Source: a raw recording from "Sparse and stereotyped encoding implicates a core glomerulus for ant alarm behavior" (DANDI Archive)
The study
The authors image odour-evoked calcium responses in the antennal lobe, the brain's first smell centre, of living clonal raider ants (Ooceraea biroi). They ask how alarm pheromones are represented across glomeruli, and how alike this is between individuals.

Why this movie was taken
It is one of many recordings, from the unilateral alarm pheromone set, in which several ants received alarm pheromones, general odorants or paraffin oil (negative control). Here a worker aged 98-104 days gets the alarm pheromone 4-methyl-3-hexanol (12%) from 2.3 to 7.3 s. GCaMP6s in olfactory sensory neuron axons (ObirOrco-QF2, 15xQUAS-GCaMP6s) brightens as calcium rises. Two-photon imaging of the right lobe; up is lateral, right is anterior, but the picture may be rotated or mirrored. 40 volumes at 0.83 per second, 0 to 47.18 s; 0.385 µm per pixel. Left: fluorescence, dim planes brightened. Right: largest dF/F among planes against the first two volumes, black 0% or less, white +157%; falls are not shown. Both are maximum projections of 8 of 33 planes (35-140 µm deep, 15 µm apart), so depth is lost. Sideways movement was corrected per plane; movement or drift in depth can still cause speckle, patches or bright edges at right. Bleaching was not corrected.

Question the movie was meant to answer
Does calcium in the lobe change around the odour pulse, and if so where, when and for how long?

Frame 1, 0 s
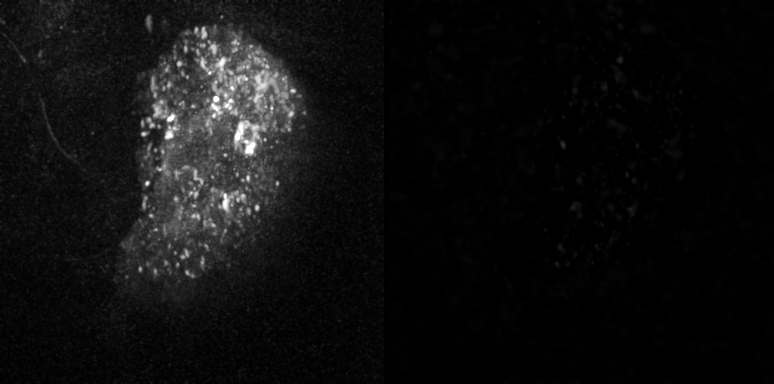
The antennal lobe is at rest, about two seconds before the alarm pheromone is released toward the antennae. Olfactory sensory neurons in the antenna send their axons here. In insects, neurons carrying the same odorant receptor generally converge on the same glomerulus, where they synapse onto projection neurons and local interneurons. This ant has about 500 glomeruli [PMC11265976], so an odour's identity can be read from which ones become active. When 4-methyl-3-hexanol opens receptor-Orco channels in the antenna, spikes should travel down the axons and let calcium into their terminals, brightening GCaMP6s. The signal is therefore the sensory input to the lobe, not the output of its projection neurons.

Resting GCaMP6s already fills the elongated lobe, with a diffuse axonal haze and many bright puncta. The puncta may be axonal swellings, reporter aggregates or autofluorescent granules, which is plausible in a worker about 100 days old; brightness alone does not mean activity. Individual glomeruli are hard to separate because planes at different depths overlap. The dF/F map is almost dark, with faint scattered specks and no glomerulus-sized patch, but this volume is half of its own baseline, so near-zero change is expected. A response to the odour would be a compact glomerular domain rising after 2.3 s.

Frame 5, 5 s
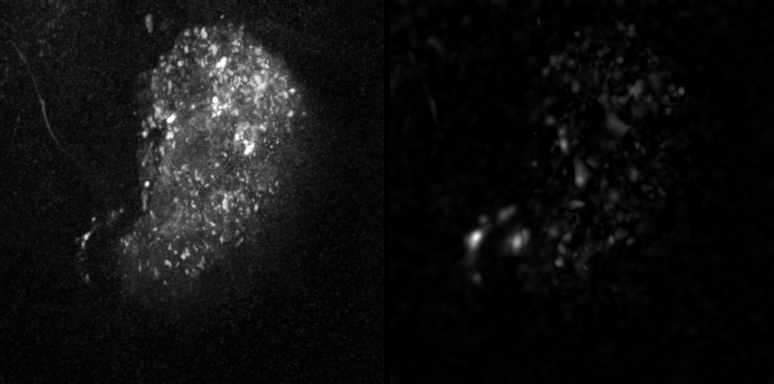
The odour has been released but may not yet have reached the antennae, and what changes most is probably the brain's position rather than its calcium. In this preparation the first five volumes are normally used as baseline, because responses typically come later [PMC11265976]. A beaded streak, absent at 0 and 1 s, appears just outside the medial-posterior edge of the lobe at about 2.4 s. With a second spot at that edge, it gives the strongest dF/F by 3.6-4.8 s. A faint thread that ran from the same edge at 0-1 s fades as the streak appears, the long fine fibre outside the lobe brightens and sharpens, and a bright ring-like cluster in mid-lobe dims, as expected if tissue moves in depth and one set of structures replaces another. The streak is probably axons or other labelled tissue entering the imaged planes; an axonal calcium rise is possible, but would not explain the fading thread.

Inside the lobe, two smooth patches, one central and one nearer the lateral end, are roughly glomerulus-sized. They are faint at 2.4-3.6 s and clearer at 4.8 s. Surrounding speckle rises too, so a response remains tentative; a decay after the pulse would support it.

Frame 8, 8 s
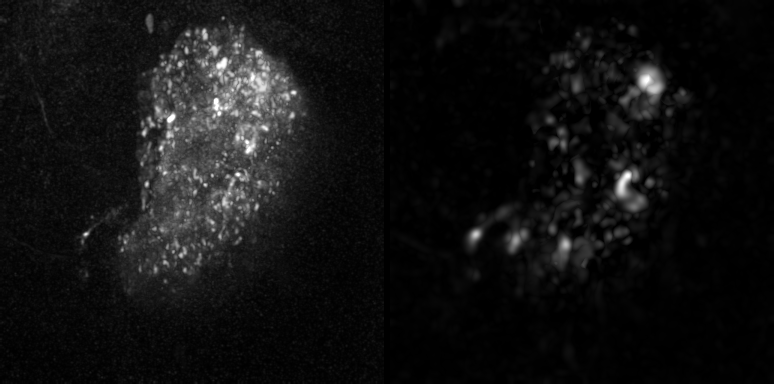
The alarm pheromone is now probably driving olfactory sensory input into a few glomeruli. A curved domain on the anterior side of mid-lobe is faint at 6 s, clear at 7.3 s and strong at 8.5 s. A rounded anterior-lateral domain, dim at 7.3 s, becomes the brightest spot by 8.5 s, and a smaller medial one rises in the same volumes. Each is compact and smooth, as expected if axons sharing a receptor fill with calcium together. The curve could be one glomerulus's terminal-rich rim or two overlapping neighbours. Most of the lobe lacks such domains, fitting the sparse alarm-pheromone coding reported in this species, where only a few of about 500 glomeruli respond [PMC11265976].

The rise comes 4-6 s after nominal onset and continues past the pulse. Sensory neurons respond far faster than that, so the lag is probably mostly odour travelling through the delivery line, with slow GCaMP6s kinetics adding a little. The streak outside the lobe and the two earlier patches barely grow, so those patches now look more like movement. The outer fibre fades from 6 s, so depth drift could still contribute.

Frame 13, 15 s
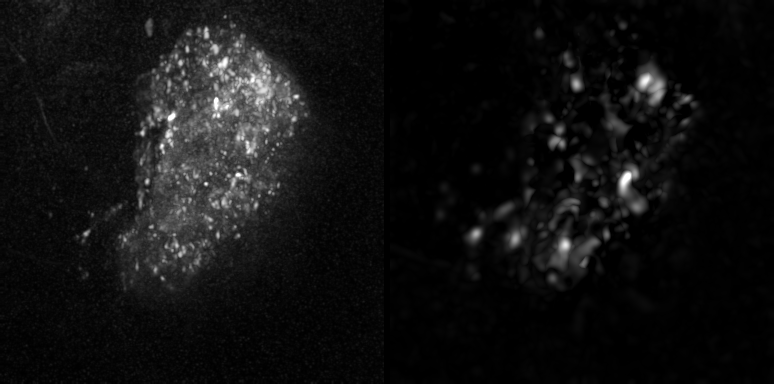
Sensory input to the anterior-lateral glomerulus has probably peaked and begun to subside, while input to the curved mid-lobe domain is splitting into two time courses. The anterior-lateral domain, about 10 µm across, grows until about 10-11 s, roughly 3 s after the nominal end of the pulse, then shrinks and dims by 13-15 s without returning to baseline. This rise and partial fall in one fixed place supports a real calcium response. The bright lateral rim of the curved domain hardly declines, but its medial part also peaks near 10-11 s and has lost about a third by 15 s. Two overlapping glomeruli now seem likelier than one. Their receptors may differ in how slowly they release the odorant, and lingering vapour or slow GCaMP6s decay could prolong the signals; drift could also hold one up.

The medial candidate from 8 s keeps its place and brightness, so a third input is plausible, although irregular patches and thin arcs around it suggest that tissue displacement contributes. A smooth, irregular patch between the two main domains is clearer from 10-11 s but ambiguous. Fragmented bright edges along the anterior margin at 13-15 s, with the persistent streak outside the lobe, probably reflect movement.

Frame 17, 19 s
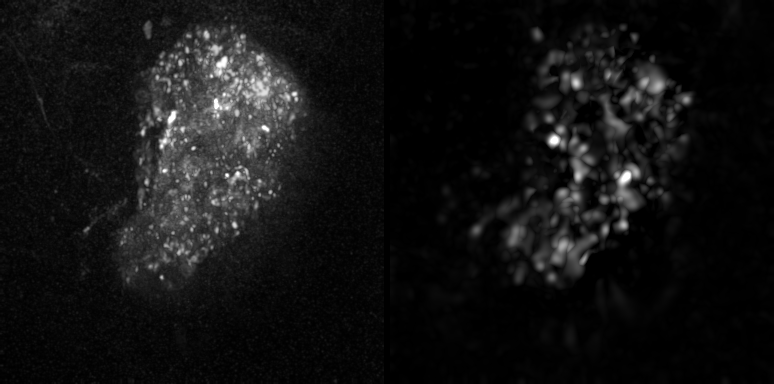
Sensory input to the anterior-lateral glomerulus keeps subsiding. Its compact bright core is down to about half its peak by 18-19 s, leaving a broader, weaker glow some 12 s after the nominal end of the pulse. The rim of the curved mid-lobe domain falls only slightly by 18 s and somewhat more at 19 s, while its medial part has already lost more than half. The rim therefore decays more slowly than both neighbours. Lingering odorant or slow receptor deactivation could sustain it, though I cannot separate these here.

The brain moves again as well. Fine patches increase at 17 s, ease at 18 s, then spread over nearly the whole lobe at 19 s, while puncta appear or lengthen and the outside streak weakens. This is more likely tissue shifting in depth than many glomeruli being recruited late. The sharp posterior spot at 19 s lies by a lengthened punctum, so it is probably displacement too. The more posterior mid-lobe patch, faint since 5 s, about doubles between 15 and 19 s as this unrest begins, which also favours movement.

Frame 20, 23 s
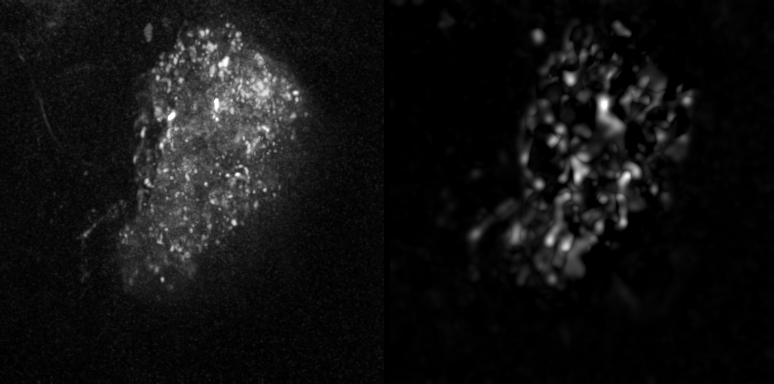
Sensory input to the anterior-lateral glomerulus has probably fallen further. Its glow is broken and weak by 21-22 s and barely stands out from surrounding patches at 23 s, continuing the decay that began after 11 s. The rim of the curved mid-lobe domain also fades and is down to about half its peak by 23 s. It declines smoothly rather than jumping with the tissue, so a slow calcium decay is likely, although a hook of puncta at its lateral end holds its brightness and is probably displaced tissue.

The brain is still shifting, probably in depth. At 23 s, within one volume, puncta along the posterior margin change shape, an arc appears along that margin, and dF/F streaks and edges appear in the medial half. The posterior spot that was sharp at 19 s dims without any new odour.

The patch between the main domains alternates (stronger at 21 s, weaker at 22 s, strongest at 23 s), too fast and uneven for a clear late response, and its brightest tip overlies a bright punctum. The more posterior mid-lobe patch rises to one of the brightest spots in the lobe by 22 s and dims slightly at 23 s. With no new odour, drift is likelier than late recruitment, though spontaneous activity is possible.

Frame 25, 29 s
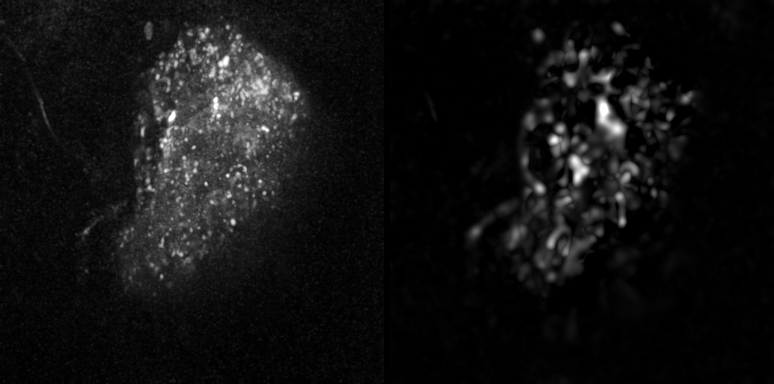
Sensory input evoked by the alarm pheromone has probably largely ended, about 20 s after the nominal end of the pulse. On the anterior-lateral side only scattered fragments remain, with no compact glomerular domain. The curved mid-lobe domain is still recognisable, but its rim weakens gradually from 24 to 29 s to about a third of its peak. This continues its slow decay; the hook of puncta at its lateral end does not fade as much, so part of what remains is probably displaced tissue.

The patch between them is now better explained by movement: it is strong at 23, 27 and 29 s but weak at 24, 25 and 28 s, and a thin arc along the posterior margin comes and goes with it. Axonal calcium reported by slow GCaMP6s should not switch like this between volumes; tissue rocking in depth could. The outer fibre also sharpens and shows slight dF/F by 29 s.

The more posterior mid-lobe patch, already bright at 22 s, dips slightly at 23-24 s, recovers by 25 s and holds through 29 s. It does not follow the rocking of its neighbour, so slow drift is likelier than late recruitment, though spontaneous activity is possible.

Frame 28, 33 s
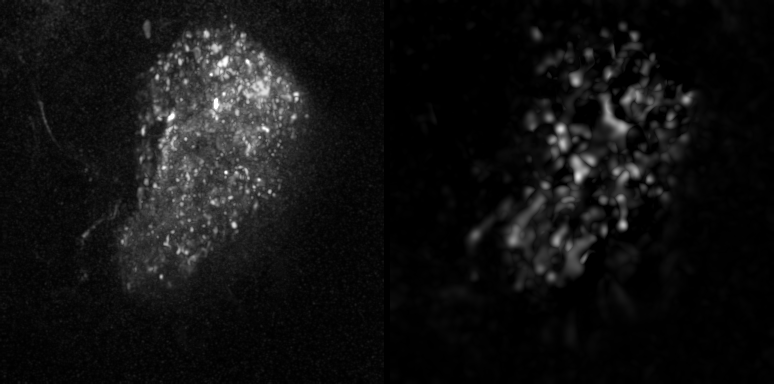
Little odour-driven input is left for this interval to show, and what changes mainly reports the brain rocking between two positions. The patch between the main domains is strong at 29 and 31 s and thin and weaker at 30 and 33 s. The arc along the posterior margin and the lateral fragments come and go with it, and puncta through the rest of the lobe switch at the same moments. Structures across the lobe switching together, and returning to nearly the same pattern, argues for tissue displacement over axonal calcium in separate glomeruli. Haemolymph pumping or gut and muscle contractions could drive this, but sampling near once per second cannot reveal its true rhythm.

The rim of the curved mid-lobe domain is now only a weak arc, about a quarter of its peak, and looks more broken up at 33 s; the hook of puncta at its lateral end is most of what is left. The more posterior mid-lobe patch persists through both positions, though dimmer at 33 s; rocking alone does not explain it, leaving slow drift or spontaneous activity. No compact anterior-lateral domain returns.

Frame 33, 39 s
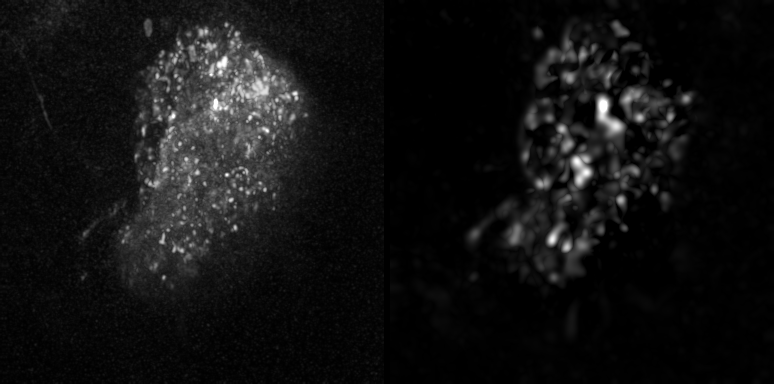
The alarm pheromone still leaves no clear new sensory input in the lobe, and these changes mainly report brain movement. The tissue shows one pattern at 34-35 s and returns at 36-38 s toward the pattern of 33 s. The patch between the main domains fades and recovers with these shifts, while a pair of medial spots does the reverse.

At 39 s the patch and the medial pair are bright together, the patch regains its sharp tip over a bright punctum, and the posterior outline appears as a broken arc. Puncta across the lobe have jumped back toward the displaced position of 23, 27, 29 and 31 s, so displacement explains the tip better than calcium. The match is close but not exact. A bright posterior punctum also dims steadily through the whole interval without following the jumps, so a slow depth drift probably runs beneath the rocking.

The more posterior mid-lobe patch persists but changes shape with position, favouring drift over spontaneous activity. The curved domain remains only a weak hook, and the anterior-lateral glomerulus shows a fragmented ring, not a renewed compact response.

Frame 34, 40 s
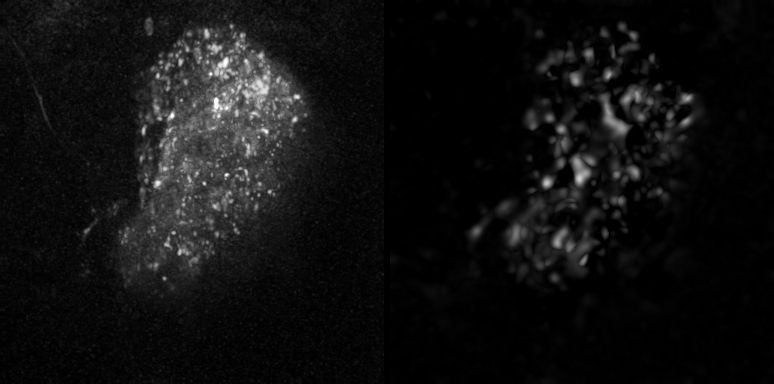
The brain moves out of the position it held at 39 s, and no new alarm-pheromone input appears. Within about one volume the patch between the main domains loses its bright tip and dims to a smooth wedge, although the punctum under that tip stays bright. The broken arc along the posterior outline largely disappears, and the fibre outside the lobe lengthens again. This supports displacement as the source of that tip: GCaMP6s in axon terminals would be unlikely to fall this steeply just as structures outside the lobe shift.

The more posterior mid-lobe patch dims but keeps its place, so a slow component, probably drift, may lie beneath the rocking. The rim of the curved domain has sunk to near the level of the surrounding tissue. The small blob left at its lateral end lies over the hook of puncta and is not decaying, so it should not be read as lingering input. The anterior-lateral glomerulus still shows only a fragmented ring, and the short streaks now at the nearby lobe margin look like edge displacement.

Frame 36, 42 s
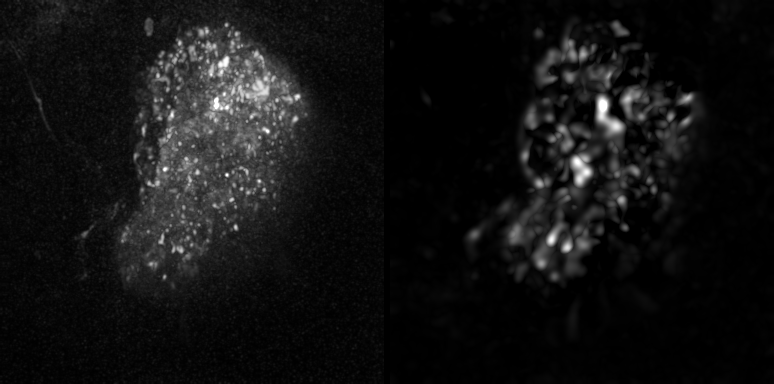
The brain jumps again between 41 and 42 s, without sign of renewed input from alarm-pheromone-sensitive axons. The lobe at 41 s largely keeps its 40 s pattern. One volume later, the patch between the main domains regains its bright tip over the same punctum, the arc along the posterior outline reappears and a loop-like profile shows at that margin, while the streak just outside the lobe hardly changes. The pattern closely matches 39 s and more loosely the earlier displaced volumes, so the tissue is probably revisiting one position while drifting slowly beneath it.

The more posterior mid-lobe patch and the medial pair already brighten at 41 s, before the jump, and stay bright through it. A gradual depth change could do this; spontaneous axonal calcium is possible but unproven. The blob at the lateral end of the curved domain dims, and the anterior-lateral ring stays fragmented, so neither suggests a second response.

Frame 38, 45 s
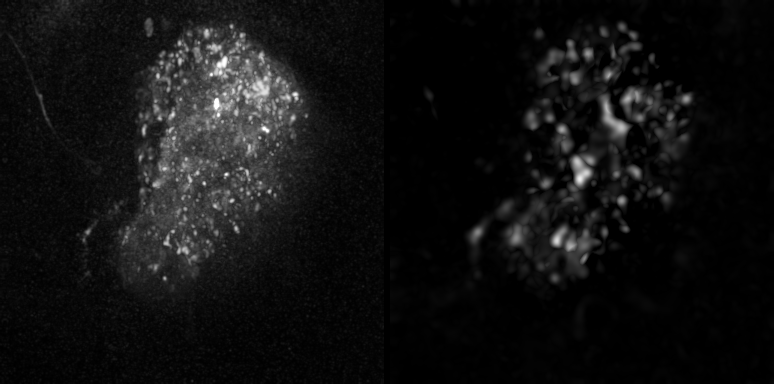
The brain stays nearly still from 42 to 44 s, then jumps again by 45 s, with no sign of new alarm-pheromone input. Within one volume the patch between the main domains loses its bright tip and dims to a smooth wedge, while the punctum under the tip stays bright. The posterior arc breaks into separate spots, and the outer fibre sharpens and lengthens. Much the same combination accompanied the jump at 40 s, so the tissue is probably switching between positions it can revisit, and the tip reports position rather than axonal calcium. The streak outside the lobe brightens a little earlier, between 42 and 44 s, and does not change at the jump, so it follows a slower movement.

The more posterior mid-lobe patch keeps its place through the jump, with only modest changes in shape and brightness. Rocking alone does not explain it; slow drift remains likelier than spontaneous activity, but neither is proven. The anterior-lateral glomerulus still shows a fragmented ring, about 38 s after the nominal end of the pulse, not the compact domain of the earlier response.

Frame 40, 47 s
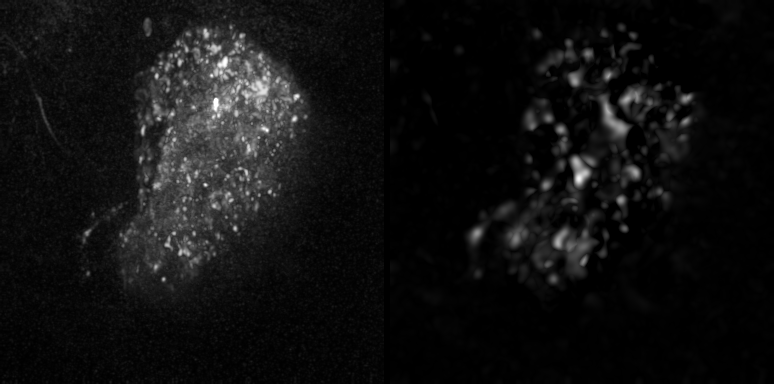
The recording ends with no renewed alarm-pheromone input, about 40 s after the nominal end of the pulse, while the brain keeps making small movements. Both spots of the medial pair flare at 46 s and fade by 47 s, as does, more weakly, a short streak at the nearby anterior margin. By 47 s the outer fibre is shorter than at 45 s, while the beaded streak outside the lobe has brightened. Such brief, mixed changes inside and outside the lobe fit a depth shift better than axonal calcium. The central wedge and the more posterior mid-lobe patch hold fairly steady, so their late brightness remains unexplained, with slow drift likelier than activity.

The best evidence for sensory input is still the anterior-lateral glomerulus, which rose from about 7 s, peaked near 10-11 s, fell to half by about 18 s and was nearly gone by 23 s; only a fragmented ring remains there. The curved mid-lobe domain probably responded too, with a rim that took until about 23 s to halve. The small medial domain rose with them but never faded cleanly. Without a paraffin-oil trial from this ant, odour specificity is unproven.

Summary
Olfactory sensory neurons carry odour signals from the antenna to antennal lobe glomeruli, where GCaMP6s reports calcium in their axons, the lobe's sensory input. At 0-1 s the lobe was near rest. From 2.4 s the tissue moved: labelled tissue appeared just outside the medial-posterior margin and stayed, while a faint thread there and a ring-like cluster in mid-lobe faded. Two compact domains then rose, a curved one in anterior mid-lobe (faint at 6 s, strong by 8.5 s) and an anterior-lateral one about 10 µm across (from 7.3 s), with a smaller medial one alongside. The anterior-lateral input peaked near 10-11 s, was at half by about 18 s and was nearly gone by 23 s. The rim of the curved domain took until about 23 s to halve, while its medial part faded sooner. Axons sharing a receptor probably filled with calcium together, while slow GCaMP6s and lingering odour could have prolonged the signal. From about 17 s slow drift, and from 23 s repeated jumps between two main positions, probably in depth, dominated the changes, and no clear second response appeared by 47 s.

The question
Partly. Calcium probably rose in at least two glomeruli after the pulse began. The anterior-lateral domain is the best evidence: dark at 0 s, rising from 7.3 s, brightest near 10-11 s, still compact at 15 s and absent as a compact domain at 29 s. Its fixed place and smooth rise and fall suit axonal calcium better than rocking. The curved mid-lobe domain, strong from 8.5 to 15 s, probably also responded: its rim decayed smoothly and did not jump with the tissue. In a second 12% recording from this ant, domains near both places rose at the same time after onset; at 0.75% the curved site rose again but the anterior-lateral one only weakly. The medial domain is a weaker candidate. The lag of 4-6 s is probably mostly odour delivery, since in this preparation responses are expected only after about the first five volumes [PMC11265976]. Late patches at 29, 40 and 47 s are mostly displacement or drift. The two-volume baseline, projected planes and absence of a paraffin-oil trial from this ant prevent a firm glomerulus count or proof of odour specificity.

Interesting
1. The two likely inputs rose within seconds of each other but faded at different rates, and the curved domain itself split into a slow rim and a faster medial part. Their receptors may differ in affinity or deactivation, and the curve may contain two overlapping glomeruli. Confidence is moderate for the difference here and low for its cause; in another ant's 12% recording the more lateral of two similar domains faded more slowly, though matching glomeruli between ants is uncertain. Repeated pulses at several concentrations, with depth-corrected single-plane traces and measured odour delivery, would test this.

2. The tissue shifted at about 2.4 s, near nominal odour onset but several seconds before the first glomerular response, and from 23 s it jumped repeatedly between the same two positions. The odour had probably not reached the antennae at the first shift, so switching of the air stream or settling of the preparation is likelier than an alarm-related movement; the later jumps could be haemolymph pumping or gut contractions. Confidence is high for movement and low for any cause. Filming the body during alarm pheromone, oil and air-only trials, with a calcium-insensitive label, would separate these.

3. Many bright puncta fill the resting lobe of this roughly 100-day-old worker. They could be axonal swellings, reporter aggregates or age-related autofluorescent granules. Confidence in any one is low. Young and old workers, with and without GCaMP6s, could be compared by spectral imaging and anti-GFP staining.

